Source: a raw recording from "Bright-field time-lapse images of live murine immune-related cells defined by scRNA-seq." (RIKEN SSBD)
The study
The depositors filmed single live mouse cells, isolated each with an automated cell picker and profiled it by single-cell RNA sequencing, which gave its type. One set covers three cell lines (T cell, leukemia, hematopoietic progenitor); the other covers primary CD4+ T, CD8+ T and B cells from blood.

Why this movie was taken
It is one of many recordings pairing a live cell's appearance with its sequenced type, and was not chosen for an event. This cell was assigned to the T cell line; the three lines were apparently imaged as a mixture (inferred from the file name). Label-free greyscale bright field, 20x objective, one focal plane: brightness is optical contrast and depends on focus, not a reporter. 30 frames, 1 min apart, 0 to 29 min. The field is 32 x 32 µm, enlarged 4x (bicubic) from 100 x 100 px (0.32 µm per original pixel, 0.08 as shown), with fixed contrast; no frames dropped or averaged. The crop appears re-centred on the cell in each frame (inferred), so travel cannot be read. No treatment or stimulus is recorded; medium, temperature and substrate are unknown.

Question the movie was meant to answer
What do the outline, size and internal bright-field texture of this cell look like over 29 min, and do they change?

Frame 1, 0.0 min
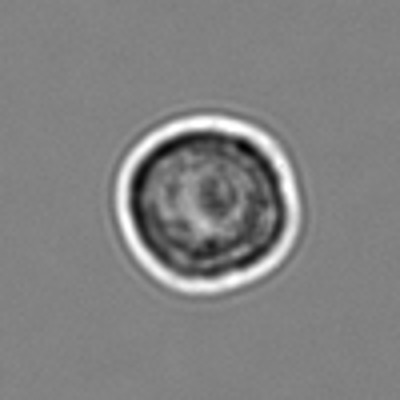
This is a single mouse T cell from a cultured line, apparently unstimulated, and at rest in the sense that it shows no polarity: it is nearly round, about 7% longer than wide, with two shallow indentations of its surface at the right and lower right but no leading lamellipodium, uropod or bleb. In suspended lymphocytes, a contractile actomyosin cortex under the plasma membrane, balanced against internal pressure, keeps the cell rounded; polarising requires that cortex to become asymmetric. Its body spans roughly 12–13 µm, well above the 6–7 µm typical of resting blood T cells, as expected of a growing, cycling line.

Contrast here comes from refractive index and focus. The unbroken, bright edge is consistent with an intact membrane and dense cytoplasm, but its strength also depends on focus. Inside, a large rounded region bounded by a curved line is possibly the nucleus, leaving a thin cytoplasmic rim that is widest on the lower side; because fine lines run parallel to the outline, some of this layering may be defocus fringes of a round cell. The broad dark patch within it could be a nucleolus, prominent in cells making many ribosomes, while small dark grains near its border may be mitochondria or vesicles. No label confirms these identities, and I see no metaphase plate or furrow.

The recording asks whether this outline, size and texture hold over 29 minutes, giving a living appearance to pair with the cell's transcriptome.

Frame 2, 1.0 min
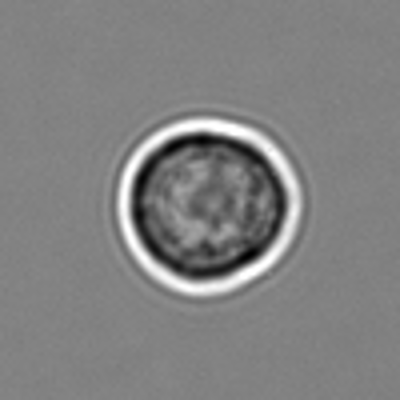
The T cell keeps its size and stays unpolarised, but its cortex is not static. Over one minute the two shallow indentations at its right and lower right fill out, leaving a blunt corner at the right between two flatter stretches of membrane, without any protrusion or bleb. Small, uneven changes in actomyosin tension could do this, since cortical actin in animal cells typically turns over within a few tens of seconds [PMC6080608]. A slight roll of a loosely attached, imperfectly round cell would look similar.

The interior has changed more than the outline. The dark central patch is now broader and fainter, and the curved line along the lower side is less distinct, while a dark grain cluster near the lower edge persists. Organelle movement, rotation or a small focus shift could each contribute; the more even dark rim makes a focus shift plausible. The patch's change makes the nucleolus reading less secure, and the nuclear boundary also remains tentative.

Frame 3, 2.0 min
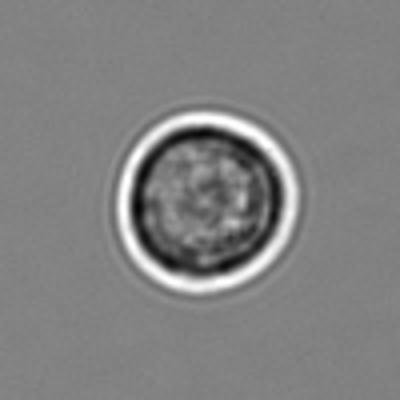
The T cell rounds up again: the blunt corner of a minute ago has relaxed into a smooth curve, with no clear change in size. That reversal fits a passing fluctuation in cortical tension, or a slight roll, better than the start of polarisation, which should deepen an asymmetry rather than erase it.

Inside, dark grains now form a crescent along the right and lower-right periphery, bordered inwardly by brighter patches, while the opposite half looks more even. This is probably organelle-rich cytoplasm, perhaps including mitochondria, beside an off-centre nucleus, a common arrangement in lymphocytes. The lower-edge cluster is no longer distinct where it lay, and a pale spot sits near there. Organelles may have moved along microtubules, but such widespread rearrangement within a minute could also come from the cell rolling or from different depths entering focus. The central dark patch has broken into smaller mottles, which further weakens its reading as a single nucleolus.

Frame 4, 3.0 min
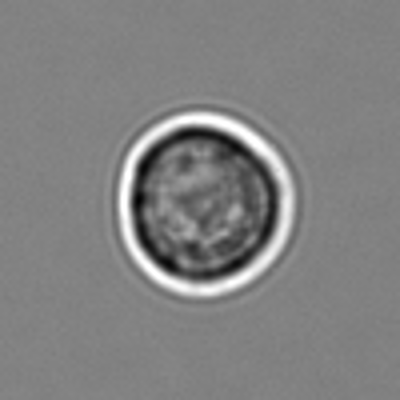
The T cell's cortex deforms again: the upper-right membrane flattens and meets the right side at a blunt shoulder, much like the one that smoothed out a minute ago, while the upper-left side also straightens slightly. Overall size holds, and nothing protrudes. A shape that comes, goes and returns within minutes suggests continuing fluctuation in actomyosin tension or small rolls of an imperfectly round cell, without a stable front or rear.

The probable organelle-rich cytoplasm still lies to one side, but its dark grains and their brighter inner border now sit further round toward the lower edge, roughly 20° clockwise. Because neighbouring features appear to shift together, a partial turn of the cell or its contents is more plausible than each organelle travelling separately. A dark notch at the left edge barely moves, so a simple whole-cell rotation does not explain everything. The centre is smoother and a dark spot appears near the top, which could be structures entering or leaving focus.

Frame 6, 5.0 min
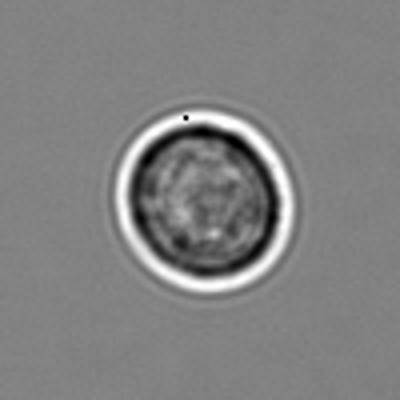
The T cell begins to lengthen instead of rounding up. The blunt upper-right shoulder softens at 4 min, but the upper-right side is flat again by 5 min, and the body becomes steadily more oval: its length exceeds its width by about 3% at 2 min, 5% at 3 min, 7% at 4 min and 9% at 5 min, with no clear change in size. A deformation that builds over three minutes is slower than a passing twitch of the cortex, yet nothing grows out and both ends stay blunt, so this is not the start of a front or rear. Uneven actomyosin tension along opposite sides could squeeze the cell this way; an oval cell slowly tipping would look similar.

The probable organelle-rich cytoplasm stays along the lower side. Its dark crescent is broad at 4 min, then weakens to a faint band by 5 min, with one compact dark spot at its lower-left end, while a bright spot on its inner border hardly moves between these two minutes. Any turn of the contents suggested at 3 min has therefore slowed. Local organelle movement, a slight tilt or changing focus could redistribute the grains. The tiny black dot on the bright rim is probably a saturated-pixel artefact, not a granule.

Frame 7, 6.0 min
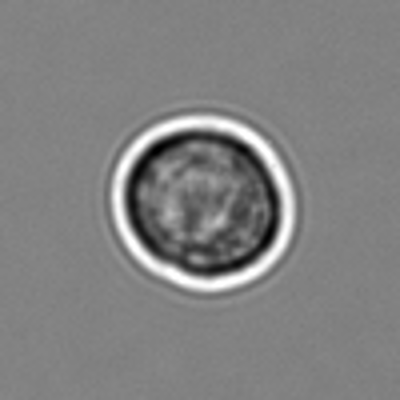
The T cell's cortex now deforms on a finer scale as well: a shallow notch appears at the lower left, and the membrane beside it forms a low bulge along the bottom, where the edge was smooth a minute ago. The lengthening under way since 2 min also continues, to about 11%, and the long axis swings from near upright toward a line from the left and upper left to the lower right, without a clear change in size. Local actomyosin contraction could pull in the notch, or a weakened patch of cortex could let internal pressure start a small bleb. The bulge barely extends past the former outline, so this is not yet a clear bleb, and a tilt exposing an existing surface fold remains possible.

Just inside the bulge, a pale patch is bordered inwardly by a dark band, while the compact dark spot nearby is no longer distinct. Organelle-poor cytoplasm may have collected there with organelles displaced behind it, though refraction at the curved edge could look similar. Dark grains are again clearer along the right and lower-right periphery, so their earlier fading probably was not organelle loss.

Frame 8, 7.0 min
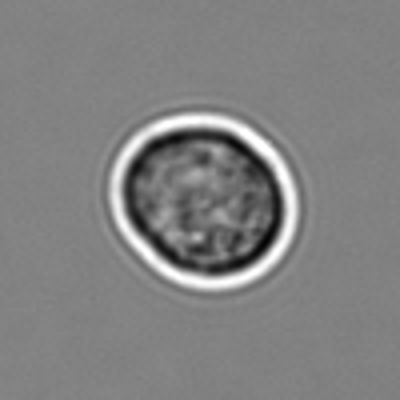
The T cell reaches the peak of the lengthening that began after 2 min: it is now about 13.2 µm by 11.3 µm, 17% longer than wide, on an axis from upper left to lower right. The lower-left and upper-right sides both flatten, the latter with a faint inward dip. Narrowing across one axis while lengthening along the other suggests a change of shape rather than growth, probably from uneven cortical tension, although a tilted oval cell could look similar. A simple in-plane turn does not explain it, because the outline becomes more elongated rather than merely reoriented. Both ends remain blunt, so neither is a clear leading edge or uropod.

The lower-left notch and low bulge are taken up within the minute, so no lasting bleb grew there. One that came and went between frames cannot be excluded: in cytotoxic T cells lacking much of their Arp3, blebs expand in about 19 s and retract in about 32 s [PMC7028084].

The pale patch inside the former bulge has faded, and dark grains with a bright spot lie just inward along the lower side. Organelles may have settled back as the cortex smoothed, but focus could contribute.

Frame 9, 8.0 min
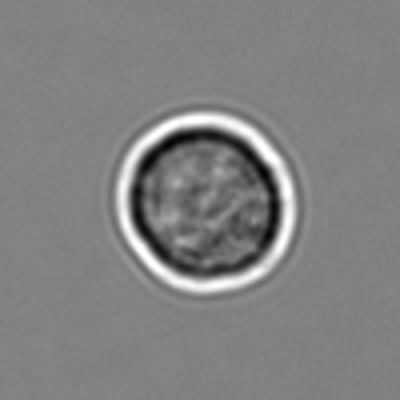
The T cell gives up most of its oval shape within a minute, from 17% to about 7% longer than wide, drawing in mainly at its left and upper-left end and returning to a nearly round body. The elongation took five minutes to build and relaxes much faster, as expected if the cortex holds a rounding tension that had been locally outweighed; it has not set up a lasting front-rear axis. The slightly smaller outline need not mean lost volume, because the cell could have become taller or tilted.

Rounding is incomplete. The faint upper-right dip has sharpened into a small kink, and the lower-right side has flattened. Uneven actomyosin contraction or a surface fold turning into view could produce either, and nothing protrudes.

Inside, dark grains remain along the lower and lower-right side, now set off from the smoother centre by a pale oblique line. That line may follow the edge or a fold of the off-centre nucleus, with organelle-rich cytoplasm beyond it, though focus could also create it. The dark spot near the top has faded, while the bright spot at the lower left persists in a more elongated form, so the interior is only partly rearranged.

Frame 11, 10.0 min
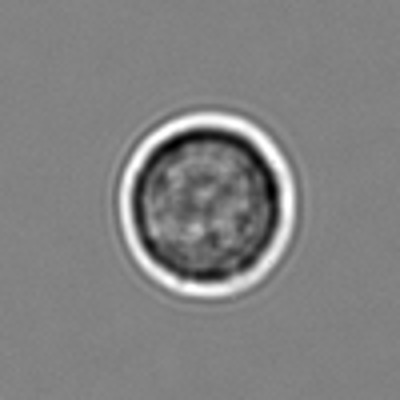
The T cell keeps reshaping its cortex without polarising. By 9 min the upper-right kink has opened into a flat side ending in a shoulder, while the lower edge has rounded out. By 10 min that shoulder has softened, and a low, broad bulge forms at the bottom between two slight indentations, leaving the body a little taller than wide. As with the lower-left bulge at 6 min, locally weaker cortex yielding to internal pressure could explain it, but it is too shallow to call a bleb, and a tilt could look similar.

At 9 min the dark grains lie in a compact chain along the lower right, and the pale line beside them now curves around the centre. That makes the edge of an off-centre nucleus somewhat more plausible than a fold. By 10 min the line is lost and the chain has broken into separate patches, so organelle movement, a small roll or changing focus probably rearranged the view.

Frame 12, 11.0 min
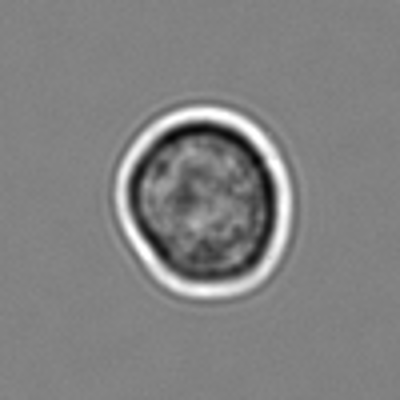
The T cell's cortex flattens along almost the whole lower-left side within a minute, and the body becomes an egg shape that narrows toward a blunt lower end. The two slight indentations beside the bottom bulge have smoothed out, so the bulge has merged into this end instead of growing into a bleb. Width barely changes while height increases slightly, which suggests reshaping more than growth. Stronger actomyosin tension along the flat side could push cytoplasm toward the ends, although a tilted, uneven cell could look similar. This is a broader asymmetry than the earlier shoulders, but one frame does not establish a front or rear, and no lamellipodium or uropod is visible.

Dark grains now gather inside the narrowed end, so the probable organelle-rich cytoplasm lies there, perhaps carried by the deformation. The bright spot above them and the dark spot at the upper left both persist, arguing against a large roll. The darker patch left of centre may be nuclear, but focus could also deepen it.

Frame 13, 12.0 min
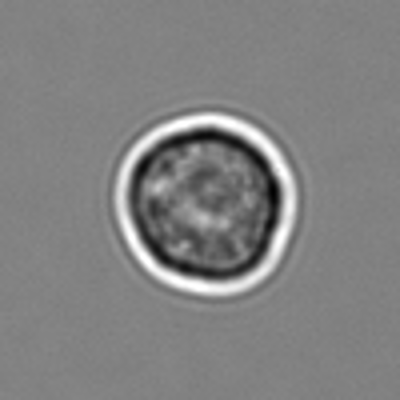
The T cell loses its egg shape within a minute: the flattened lower-left side bows outward, the body shortens from top to bottom, and width and height become nearly equal. The asymmetry at 11 min therefore did not mature into a front and rear, and probably reflected a temporary imbalance in cortical tension. Rounding is again incomplete. The lower-right side now flattens with a slight inward dip, and the upper-left side straightens toward a blunt corner at the top, so deformation has moved around the cortex rather than stopped. A small tilt could contribute.

As the narrowed end widens, its dark grain cluster separates into looser patches, while another dark patch becomes distinct along the left side. Organelles may have spread with the cytoplasm, though focus could reveal different ones. The upper-left dark spot persists, and the bright spot above the grains becomes a short band, again arguing against a large roll. The darker central patch has shifted rightward and become mottled, so its nuclear identity remains uncertain.

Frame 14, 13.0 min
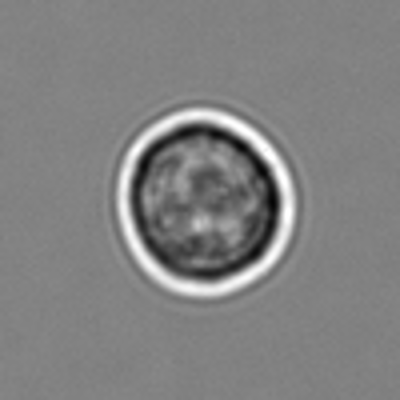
The T cell's cortex keeps shifting where it yields and where it holds. The dip on the lower-right side fills out within a minute, while a new shallow indentation appears nearer the bottom and the upper-right side flattens. The body becomes slightly taller and a little narrower, so this is probably reshaping without growth. The indentation could have travelled around the cortex, or one contraction could have relaxed as another began; one-minute sampling cannot separate these. Rotation of the whole cell is a poor explanation, because the bright spot above the lower grains stays nearly in place. Nothing protrudes, and no front or rear forms.

The looser dark patches along the lower side join into a broader band, so the probable organelle-rich cytoplasm still lies there. The upper-left dark spot has blurred and the bright patch near the left edge has faded, as a small tilt, local movement or focus change could produce. The central dark patch is more compact again, but its recurrence does not establish whether it is nuclear.

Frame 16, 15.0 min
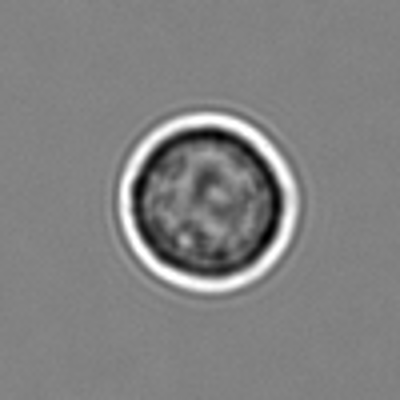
The T cell tightens into one of its roundest shapes so far, after a brief deformation. At 14 min its lower-left side flattens and the lower-right indentation sharpens, pinching a blunt lower end; by 15 min both have largely relaxed. The body has shortened from top to bottom without clearly widening, so its outline is slightly smaller. Cortical tension could have drawn it into a taller, rounder form, but a tilt or focus change could also shrink the outline, so volume loss cannot be inferred. Slight flattening at the upper right and a faint kink at the left remain, without protrusion.

The central dark patch keeps a hooked form around a pale spot at 14 and 15 min, which makes a single internal structure, perhaps nuclear, somewhat more plausible. Dark grains still lie toward the bottom, now more compact. The earlier bright spot becomes diffuse at 14 min, and a compact one appears nearer the lower-left edge at 15 min. This could be a displaced organelle or a different one entering focus.

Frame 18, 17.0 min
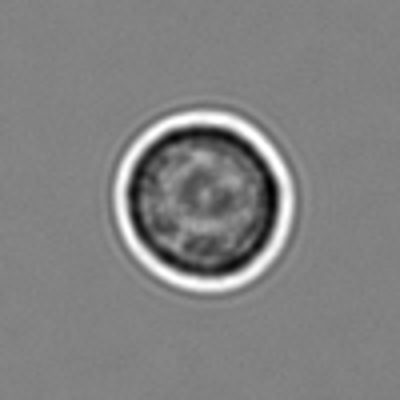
The T cell flattens two opposite stretches of cortex and then partly relaxes them, again without polarising. At 16 min its upper-right and lower-left sides straighten, with a shoulder at the right and a slight dip near the bottom. By 17 min these features soften, leaving a nearly round body with a flatter upper right. That side has flattened repeatedly, so a persistently stiffer cortical patch or a fixed irregularity in the cell's shape is possible. Size barely changes and nothing protrudes.

The central dark patch survives all three minutes, spreading from a hook to a broken ring around a smaller pale spot, with a pale arc below it. This persistence favours a real structure, perhaps a nucleolus within the nucleus, but a round cell acts as a lens and could create similar rings. The compact bright spot at the lower left is gone by 16 min, so it was probably a structure passing through focus. Dark patches remain along the lower side, where organelle-rich cytoplasm probably persists.

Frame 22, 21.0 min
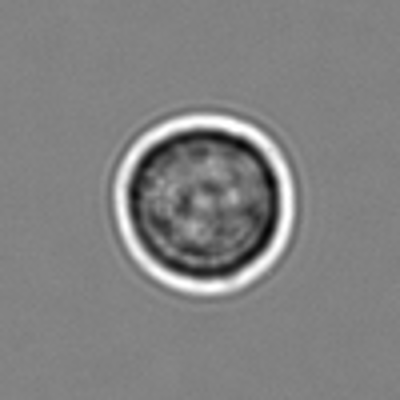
The T cell's cortex grows quieter. It still fluctuates, becoming marginally taller than wide at 19–20 min, and shallow kinks mark the upper-right and lower-right membrane at 21 min, but departures from a circle average about 0.09 µm over 18–21 min against about 0.17 µm before, with size unchanged. More even cortical tension would do this; gradual settling of the cell on its support, or an oval cell turning end-on, are alternatives. No front or rear forms.

The interior changes more. At 18 min the central dark patch closes into a fairly complete oval ring, then fades at 19 min and breaks into small dark and pale patches by 21 min. The ring at 18 min lies within about half a micrometre of the cell's centre, inside a pale band that also follows the outline, as focusing by a round cell would produce. My nucleolus reading at 17 min therefore weakens, although a central nucleus could add to the pattern. An interphase nucleolus would not normally disperse this fast; nucleolar breakdown before mitosis is possible, but no condensed chromosomes are evident.

A compact dark grain near the left edge, possibly one vesicle or other organelle, shifts down by about 0.7 µm and then up by about 1.1 µm between 18 and 20 min, more like jitter than directed transport; two grains are visible there at 19 min, so its identity is not certain. Dark patches, probably organelle-rich cytoplasm, remain along the lower side.

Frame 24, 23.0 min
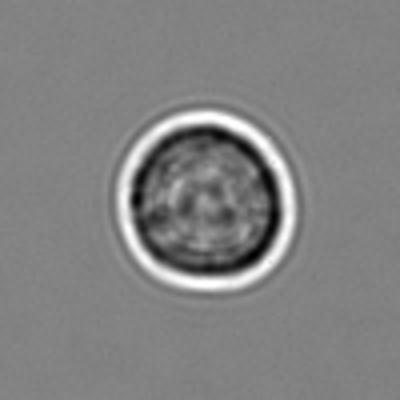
The T cell smooths both membrane kinks by 22 min, then flattens a long stretch of upper-right cortex by 23 min, leaving a blunt corner at the top. The bottom also flattens, while the lower left and lower right stay rounded, so the outline becomes faintly three-sided. This differs from 16 min, when opposite sides flattened as a pair, and it is shallower; uneven cortical tension still reshapes the cell without an established front or rear. The upper right's return as a flat side favours a persistent stiff patch or fixed irregularity there. Size hardly changes and nothing protrudes.

Two dark patches beside the pale centre persist from 21 min, and a third joins them at the lower right by 22 min and remains. The central structure therefore did not keep dispersing, which makes nucleolar breakdown before mitosis less likely. The patches could be several nucleoli or the dense chromocentres typical of mouse nuclei, though lensing remains possible.

The lower dark band becomes beaded, then fainter, until the lower side is no longer darker than the rest of the periphery, while a dark patch near the left edge grows compact, so organelles or focus have shifted locally.

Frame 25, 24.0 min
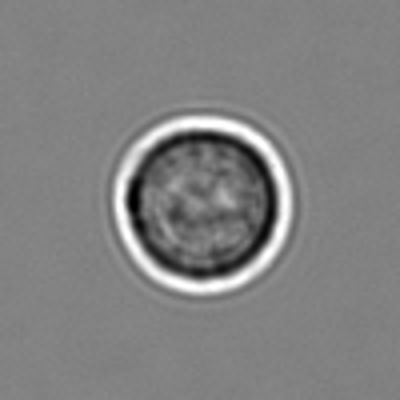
The T cell rounds up once more: the long flat upper-right side bows out and the blunt corner at the top disappears within a minute, with no clear change in size. Because that side can recover a smooth curve, a fixed irregularity there looks less likely, and a cortex that repeatedly tenses and relaxes fits better. The upper-left side is now slightly flattened with a weaker refractile edge, and a tiny kink marks the bottom, so small deformations persist without protrusion or polarity.

Inside, the dark patch left of centre persists, but the lower-right one spreads into a faint band, making separate nucleoli or chromocentres harder to count. The compact patch near the left edge is no longer distinct, while the dark rim beside it thickens. An organelle may have moved against the cortex, but a slight tilt would also explain this. A pale oblique line at the lower left may trace part of the nuclear border, though focus could create it.

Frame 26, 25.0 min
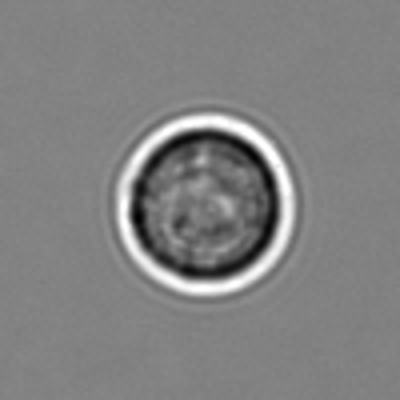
The T cell stays nearly round as its small deformations move around the cortex. The upper-left membrane bows out again and regains a strong refractile edge, and the tiny kink at the bottom smooths, while a short stretch at the lower left flattens and ends in a slight corner. Local changes in actomyosin tension or a small tilt could do this. Size is essentially unchanged, and nothing protrudes or polarises.

Inside, the lower-right dark patch regathers, and the one left of centre becomes more compact, with the bright spot right of centre still nearby. Separate nucleoli or chromocentres therefore become more plausible again, and the patch's faint spread at 24 min was probably tilt or focus. The pale oblique line now appears as part of a broken arc curving beneath both patches, as the border of a nucleus containing them might, although lensing by a round cell can also make concentric arcs. The thickened dark rim at the left splits into two weaker spots, so any organelle pressed there has shifted or left focus.

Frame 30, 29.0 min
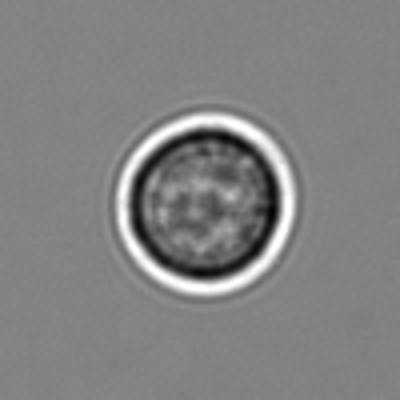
The T cell ends unpolarised, at the size it began and rounder: departures from a circle average about 0.08 µm over 18–29 min, half the 0.17 µm of 0–17 min. The cortex still fluctuates. The lower-left corner smooths by 26 min as the upper right flattens with a slight dip and the lower left flattens faintly opposite it, briefly making the cell about 6% longer than wide. That dip softens, a lower-right notch appears at 28 min and is gone by 29 min, when only a small kink at the top and slight flattening at the upper left remain. Such brief, shallow deformations fit uneven actomyosin tension, with small rolls as an alternative; none matures into a bleb, leading edge or furrow.

Inside, dark patches flank a pale central spot at 26–27 min, become indistinct at 28 min and form a broken ring around it again at 29 min. They now lie roughly 0.5–0.8 µm below the cell's centre, whereas at 12–16 min the central dark patch lay about as far above it. A symmetric lens effect alone would stay centred, so a real structure, perhaps the nucleus, has probably shifted or the cell has slowly tilted. Pale patches meanwhile occupy much of the lower side, dark for most of the first 20 minutes, with a dark patch at the upper right, which the same shift or tilt could explain. Over 29 minutes size holds, the outline calms, and texture changes within every minute.

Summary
This cultured mouse T cell probably keeps its rounded form through a contractile actomyosin cortex working against internal pressure, a mechanism known from other cells but not labelled here. Over 29 minutes the outline repeatedly deforms and recovers. From 2 to 7 min the cell lengthens steadily until it is about 17% longer than wide, with a shallow notch and low bulge at 6 min; it loses most of this within the next minute. An egg shape with a long flat lower-left side at 11 min is lost by 12 min. Opposite sides flatten together and relax at 16 min and, faintly, at 26 min. From about 18 min the deformations are half as large, and the cell ends almost circular. No lamellipodium, uropod, clear bleb or furrow forms, so no asymmetry becomes lasting polarity. Small rolls of an uneven cell could cause some of these changes.

The interior rearranges more: dark grains, probably organelles, lie mostly along the lower side for about 20 minutes, but this side is no longer darker from about 22 min and carries pale patches by 29 min. Central dark patches fade and return, and their position drifts from just above the cell's centre at 12–16 min to just below it at 24–29 min.

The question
Partly answered. Outline and size are answered well: the cell body stays about 12–13 µm across, its projected area varying by only about 1%, and it is near-round with departures peaking at 7 and 11 min. I see no lasting growth or shrinkage, although one projected outline cannot measure volume. The outline does show a trend: departures from a circle average about 0.17 µm up to 17 min and 0.08 µm afterwards.

Texture clearly changes, from a dark central patch and lower grain band at 0 min to mottles at 21 min and a broken ring at 29 min. Overall texture contrast shows no steady trend, but the loss of the dark lower side and the downward drift of the central patches are gradual. Their cause is unresolved, because one focal plane cannot separate organelle movement, cell tilt and defocus. Travel cannot be read, and one cell cannot show what typifies this T cell line: of three others from the line in this dataset, two deform more, reaching length-to-width ratios above 1.2, and a third throws out obvious bleb-like protrusions.

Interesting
1. The cortex deforms and recovers, often with the upper-right and lower-left sides flattening in the first 17 min, then becomes quieter. This could reflect pulsed actomyosin contraction that fades, a recurrently stiffer patch, or a cell settling on its support. Rising tension before mitosis is another possibility, but no condensed chromosomes are evident. I am fairly confident of the shape changes, but not of the cause. Imaging F-actin and myosin every few seconds, with and without blebbistatin, would test it; confocal stacks would expose rolling.

2. Dark patches repeatedly surround a pale central spot (18, 21, 26–27 and 29 min). At 18 min the ring is nearly centred on the cell, as a lens effect would be; later it lies off-centre, which favours a real structure such as chromocentres or nucleoli. Confidence is low. A live DNA dye, a nucleolar marker and a focus series would distinguish these.

3. The lower-side grains give way to pale patches as the central patches drift downward. The nucleus may have shifted and mitochondria or vesicles been repositioned, perhaps with the centrosome, or the cell may have turned slowly. Confidence is low. Nuclear, mitochondrial and centrosome labels in 3D, with and without nocodazole, would test whether microtubules move them.

